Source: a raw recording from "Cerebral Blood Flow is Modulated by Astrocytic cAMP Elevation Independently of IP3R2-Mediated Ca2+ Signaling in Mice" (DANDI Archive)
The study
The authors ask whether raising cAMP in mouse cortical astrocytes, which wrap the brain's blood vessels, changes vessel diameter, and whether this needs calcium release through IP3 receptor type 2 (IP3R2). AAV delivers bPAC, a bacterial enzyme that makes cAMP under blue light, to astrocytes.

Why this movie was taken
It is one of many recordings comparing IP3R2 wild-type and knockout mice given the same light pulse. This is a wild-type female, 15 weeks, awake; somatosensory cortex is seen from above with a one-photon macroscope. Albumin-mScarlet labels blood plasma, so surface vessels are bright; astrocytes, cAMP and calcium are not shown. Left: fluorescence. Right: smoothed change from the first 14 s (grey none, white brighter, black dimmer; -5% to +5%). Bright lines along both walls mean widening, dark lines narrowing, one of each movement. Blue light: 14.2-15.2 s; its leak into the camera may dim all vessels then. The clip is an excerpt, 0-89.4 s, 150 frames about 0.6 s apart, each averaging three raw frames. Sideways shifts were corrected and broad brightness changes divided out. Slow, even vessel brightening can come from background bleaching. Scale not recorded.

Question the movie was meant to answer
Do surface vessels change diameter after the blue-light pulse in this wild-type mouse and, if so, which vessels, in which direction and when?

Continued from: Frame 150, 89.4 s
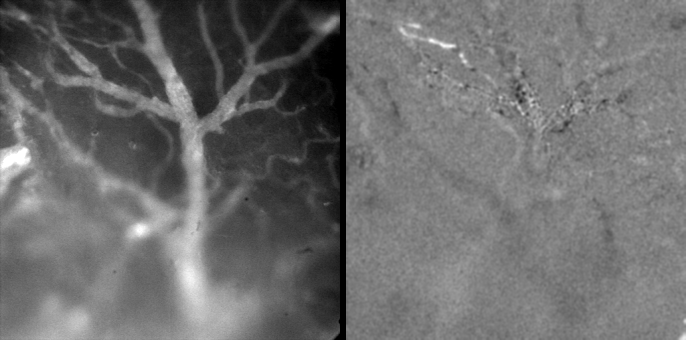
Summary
Labelled plasma outlines the pial vessels over this awake mouse's cortex: a probable vein trunk with tributaries, and thin vessels that may be arterioles. Astrocytes could alter arteriolar smooth muscle, whereas veins change mostly passively. The oblique vessel alternately brightens and dims throughout, including before light. Its changes reach the trunk's far side about 0.4 s after its larger limb, so it probably drains plasma-rich and red-cell-rich blood toward the trunk.

The curved and winding vessels, joined by a path past the junction and across the trunk, brighten and dim together, without lag, while the veins do not follow. They are bright at 7.8, 13.2-15.6, 22.8, 33.6, 40.8, 53.4, 60.6, 69.6 and 81.6 s and dim soon after most of these. The swing around the pulse begins before the light. At the bright phases the curved vessel is about a tenth wider, so this is probably arteriolar vasomotion, which pial arterioles of unanaesthetised mice show and venules hardly do [PMC12096159]. One thin vessel among the upper tributaries changes lastingly: faint at 12.0-13.8 s, before the light, it fades, returns by 26.4 s, steps up at 65.4-67.2 s and is longer and brighter at 89.4 s. The trunk shows no lasting wall lines.

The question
The movie answers this partly. The trunk and larger tributaries show no sustained widening or narrowing: 24.6, 41.4, 70.8 and 89.4 s lack continuous paired wall lines. Such lines can be seen in this preparation, since an arteriole in another field of this mouse shows them, even before light. The oblique vessel's changes fill its lumen and began before light, so they do not show a cAMP response. The curved and winding vessels show brief swings, no larger after the pulse than before, and their average level barely moves.

The exception is the thin upper vessel, which may widen slowly. Its line stays in place while its contrast more than doubles, so movement explains it poorly, but extra plasma could. Because it was already brightening before the pulse, it cannot be assigned to cAMP. Small arteriolar responses remain unresolved, and without a no-light control or confirmation that bPAC raised cAMP here, this recording cannot exclude an effect.

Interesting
1. The oblique vessel's two limbs often carry different blood, and the larger limb dominates: the shared vessel follows it almost exactly (correlation 0.96) but the thinner limb only weakly (0.3). Local haematocrit may fluctuate upstream. I am fairly confident that its content changes, less so of the cause. Labelling red cells as well as plasma, with faster imaging, would test this.

2. Beyond the junction, its signal stays a distinct band reaching the trunk's far side (41.4, 70.8 s). It may be an unmixed stream or a vessel passing beneath; I cannot choose. The small patches that dim early at the junction (42.6, 84.0 s) probably belong instead to the arteriole-like path passing there. Two-photon depth stacks with red-cell tracking would separate them.

3. The thin upper vessel brightens over about a minute, partly in one step, while the larger veins do not. It could be a slowly dilating arteriole or a small vessel filling with more plasma. My confidence in any link to astrocytic cAMP is low, because the rise began before light. Two-photon diameter measurements with a smooth muscle marker, repeated pulses and bPAC-free light controls would test it.

